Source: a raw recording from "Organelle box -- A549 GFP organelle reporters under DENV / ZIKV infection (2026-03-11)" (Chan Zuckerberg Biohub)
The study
Live A549 human lung adenocarcinoma cells, each well carrying one GFP-tagged organelle marker (MAP1LC3B, LAMP1, PNPLA2, RPL36, EDC4 or GOLGA2), were imaged every 6 hours on a spinning-disk confocal in two uninfected wells, one Dengue-infected and one Zika-infected well per marker.

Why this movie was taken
It is one of 17 uninfected control fields for EDC4 (wells A5 and B5), to set beside 9 Dengue and 9 Zika fields. This field is from well A5; fields of one well may overlap and are not independent replicates. Left, grey: GFP-tagged EDC4, a P-body marker, as a maximum projection that may not span the whole cell depth, reduced in size, gamma 0.7; the brightest parts can saturate. Right, grey: label-free phase of the same field, one plane. Contrast is fixed across the movies, with no added correction for bleaching, drift or focus. Only 4 frames, at 0, 6, 12 and 18 h after the first; 0.353 µm per pixel. Cells can move, divide or detach unseen between frames. No channel reports infection, and the machine-predicted nucleus and membrane channels are not shown. The field was not chosen for what it shows and may be uneventful.

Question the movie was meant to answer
How is the EDC4 signal distributed in uninfected cells, and do it and the cells change over 18 h, as a baseline for the infected wells?

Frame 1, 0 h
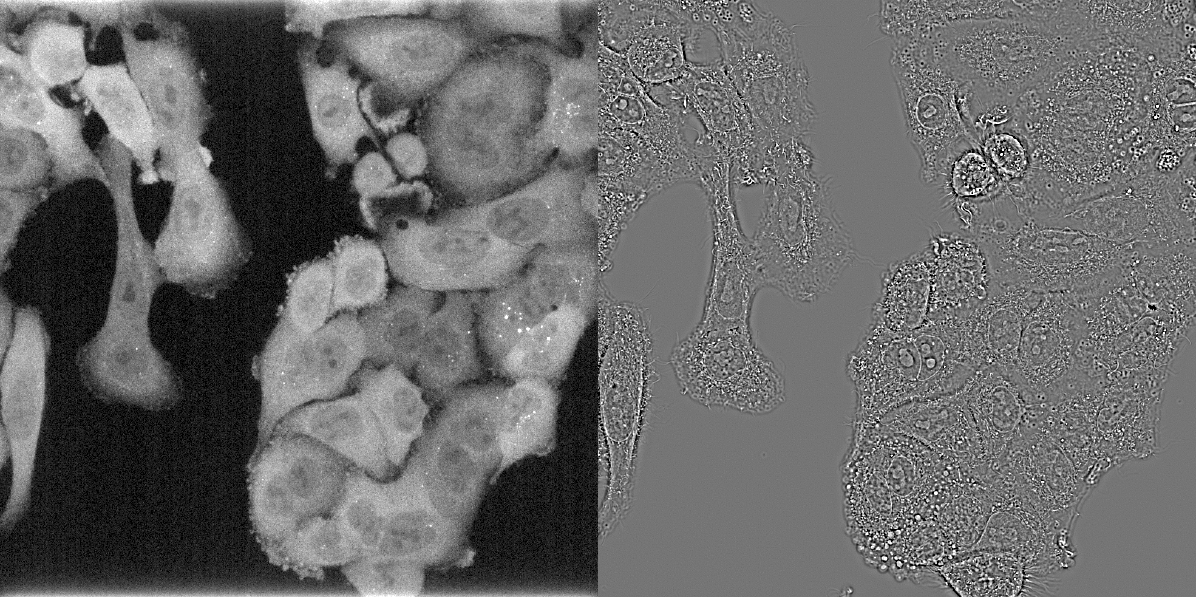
These A549 cells, an epithelial line from a lung adenocarcinoma, carry a GFP tag on EDC4, a scaffold for the mRNA decapping enzyme DCP2 and its regulators (PMC13103063). In other work, EDC4 is a core part of P-bodies, membraneless condensates of untranslated mRNA and decay factors, whose number and size vary with translation, stress and the cell cycle. Flaviviruses can disturb P-bodies (West Nile virus makes them fewer and smaller in HeLa cells, PMC5309953), so this uninfected field asks how much the pattern varies without virus.

At the start, most cells show GFP signal spread through the cytoplasm, with few puncta, probably P-bodies. Two overlapping cells in the island hold the largest, brightest spots, and at least two others hold tight groups of finer ones; aggregates or autofluorescent granules are not excluded. Nuclei are only modestly dimmer than cytoplasm, with darker nucleoli, so out-of-plane cytoplasm, nuclear protein or cell background may contribute, and the diffuse signal need not all be EDC4.

The cells form cohesive islands around an open gap, which one thread already spans in phase. A long strap with a broad front holds two nuclear outlines, so it is probably two cells in line, and a cell at the island's margin has two nuclei pressed together. Two adjoining rounded cells, full of refractile granules and ringed by thin fibres, may be new daughters or cells losing adhesion.

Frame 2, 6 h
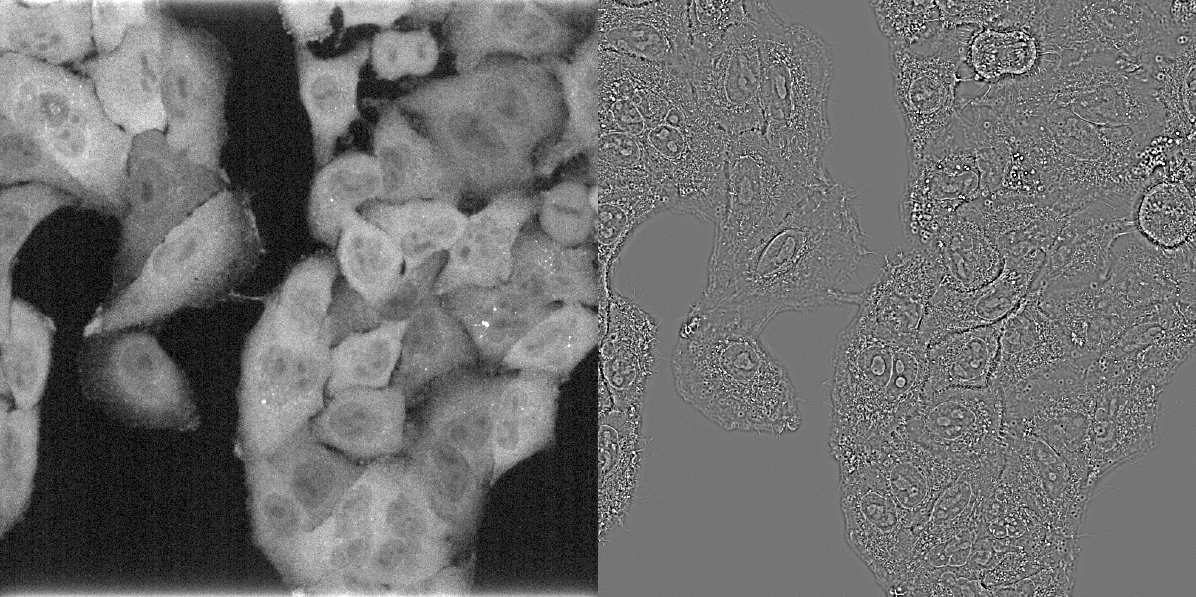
The island is proliferating and rearranging while the GFP signal stays mostly dispersed. A rounded cell near the upper edge is pinched into two lobes, each with a dark bar, probably separated chromosome sets in late anaphase or telophase; another at the island's far side has a single dark midline band, probably aligned chromosomes. Neither shows bright puncta. P-bodies dissolve in mitosis in other work (PMC12873205), though many interphase cells here also lack puncta. Where the rounded pair stood, two neighbouring flattened cells now carry the same kind of refractile granules, which favours daughters respreading over adhesion loss, although the 6 h gap prevents proof.

Cells at the gap have also moved. The strap has resolved into an upper cell and a foot that is now separate, still touching thin lamella in phase. A neighbour has become a polarized wedge, and a thicker process, perhaps a filopodium or retraction fibre, joins several fine threads bridging to the opposite island.

Most cells still show few puncta. Bright spots remain in the same two neighbouring cells, fewer in one, with a finer group in a cell beside them; the binucleate cell at the margin now has one conspicuous spot. Puncta therefore vary from cell to cell without virus; their identity as P-bodies remains unproven.

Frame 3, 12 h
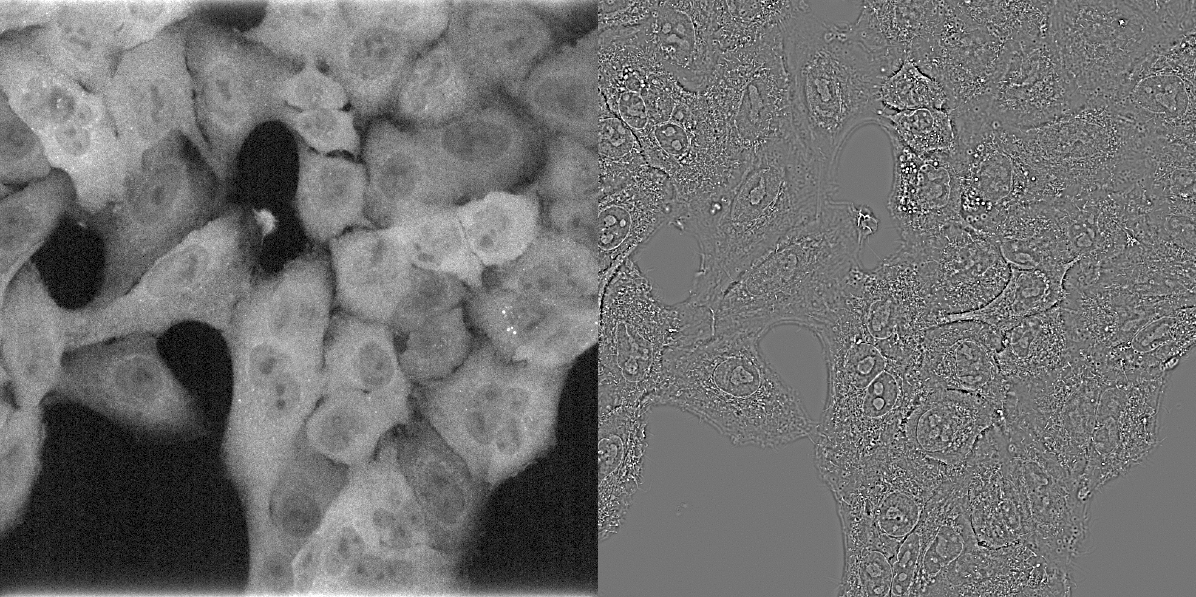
The two islands are merging as cells spread into the gap and form contacts across it. The wedge-shaped cell now meets the opposite island along a broad front where only thin processes reached before, and the cell below it has also spread to its neighbours. Their contacts divide the open channel into rounded pockets, the two enclosed ones roughly 840 and 550 µm². The smooth, concave edges suggest margins under tension, perhaps with actomyosin cables as in other epithelia, but actin is not labelled. A small bright body inside one pocket, knotted in phase and tethered by a thread, could be a retracted protrusion or a cell fragment.

Two small, tightly apposed cells now occupy the site of a tapered interphase cell at the island's margin, which is no longer recognisable. They are probably its daughters, from a division completed unseen between frames. The pinched cell lay about 35 µm away, and well-spread cells now cover its site; it could be the source only if its daughters had moved. The other rounded cell is no longer evident, consistent with respreading after mitosis, though its outcome was not seen. The granule-laden pair remain neighbours.

The GFP signal stays largely diffuse through this rearrangement. One bright cluster persists in the same part of the island, while puncta are sparse elsewhere, so spreading and contact bring no general rise in visible puncta.

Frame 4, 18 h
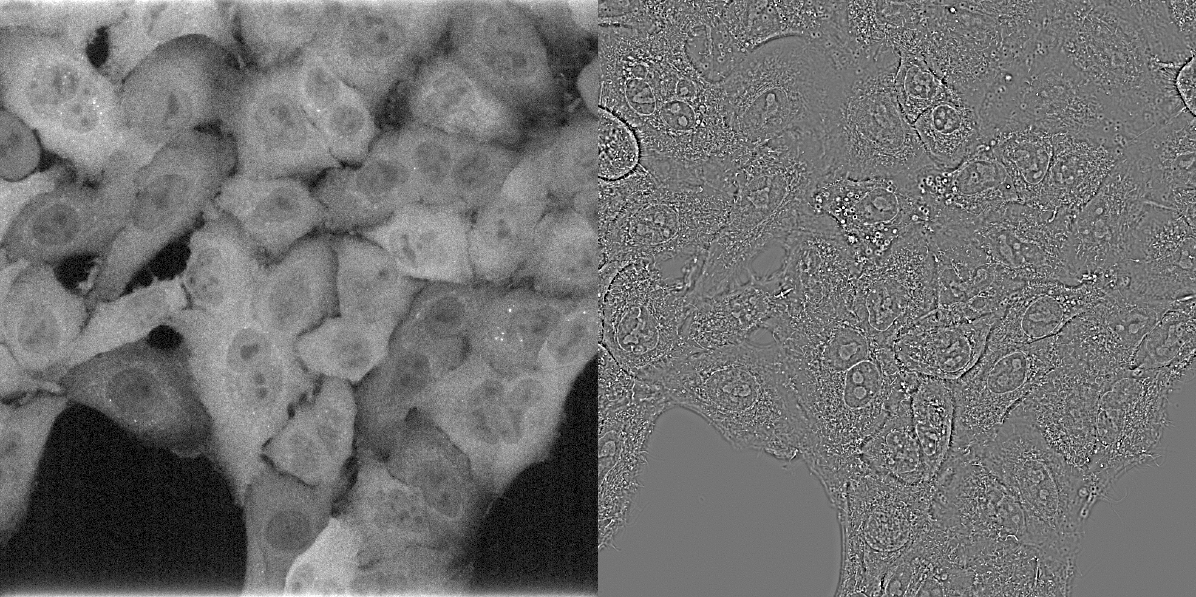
The cells have nearly sealed the pockets between the former islands, while the large outer spaces remain open. The dim lower cell now abuts its tall neighbour where most of a pocket lay, leaving a hole of about 70 µm², and other cells, one full of refractile granules like the earlier pair, have filled the upper pocket. Crawling, spreading and crowding could all contribute. The bright tethered body is gone, its fate unseen.

Closure is not one-way: the wedge cell has narrowed to a blunt, ragged-edged strip, and a slit has opened along the neighbour it touched at 12 h. It probably partly retracted as contacts remodelled.

The two small apposed cells are flatter, with clear nuclei, supporting their reading as respreading daughters. Rounded cells at both side edges may be entering mitosis or losing adhesion. The tall cell still holds the same two adjacent nuclei, one with a single large nucleolus and one with two, and no visible border between them, so it is probably binucleate. A cell of the former left-hand island also holds several nuclei of unequal size, as it did earlier.

The GFP signal remains mostly diffuse with sparse puncta. The long-standing cluster persists as a few spots, most of them dimmer, and a small group of spots now lies beside the nuclei of the multinucleate cell. Puncta thus come and go in individual cells without spreading through the sheet.

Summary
EDC4 scaffolds mRNA decapping and, in other work, is a core part of P-bodies. In these uninfected A549 cells the EDC4-GFP channel stayed mostly diffuse for 18 h, with sparse puncta in most cells and bright clusters in a few, while the cell sheet reorganised around it.

At 0 h, separate islands faced an open channel, and a rounded pair looked like new daughters or cells losing adhesion. By 6 h two flattened cells with similar refractile granules occupied the pair's place, one rounded cell was in late division, another probably in metaphase, and thin processes bridged the channel. By 12 h spreading cells had joined the islands, leaving smooth-edged pockets, and two small apposed cells stood where a tapered interphase cell had been, probably its daughters. By 18 h most pockets had nearly sealed, although the wedge cell had narrowed and a slit had opened beside it. Migration, spreading and proliferation probably all contributed, but six-hour gaps hide their order and prevent secure lineage tracing.

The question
Partly answered. All four frames show the signal mainly diffuse, weaker in nuclei and weakest in nucleoli, with few visible puncta in most cells. Bright spots are most numerous at 0 h, mainly in two neighbouring cells with finer groups in others; fewer stand out later, one cluster recurs throughout, and a new small group appears in another cell at 18 h. Puncta do not visibly rise as the sheet closes. Typical cell brightness falls about 13% by 18 h, and other mostly diffuse control fields also lose brightness and visible specks, so bleaching, focus or cell flattening may explain part of the decline. Faint specks sit near the noise, and small or out-of-range P-bodies could be missed. The cells themselves change substantially, so crowding and division must be allowed for when comparing infected wells.

This field also does not show the full range of its own well: in another uninfected field of A5, a few cells hold many bright puncta in a cytoplasm dimmer than their neighbours'. Tag expression or condensation therefore varies greatly between cells, and the diffuse signal cannot all be assumed to be EDC4. Such cells must be balanced across wells before any difference is attributed to virus.

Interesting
Bright clusters recur in one neighbourhood for 18 h. They could be long-lived enlarged P-bodies in one cell or its relatives, or aggregates or autofluorescent granules. Recurrence is fairly clear; identity is not. DDX6 or DCP1A co-staining, an untagged control and cycloheximide, which dissolves many P-bodies, would help; the untagged control would also show how much of the diffuse signal is background.

The tall cell shows two adjacent nuclei without a visible border in all four frames, recognisable by their nucleoli, and another cell holds several unequal nuclei. They are probably binucleate and multinucleate, perhaps from failed cytokinesis or fusion, and are part of the uninfected baseline. A membrane label, DNA content measurement and faster imaging of their origin would test this.

Pockets at 12 h have smooth concave margins, yet by 18 h a ragged slit borders the narrowed wedge cell. Gap closure may combine tension-bearing edges with crawling and reversible contacts. The shape changes are clear; the mechanism is a guess. Imaging actin, myosin and E-cadherin every few minutes, with and without myosin or Rac inhibition, could separate these.

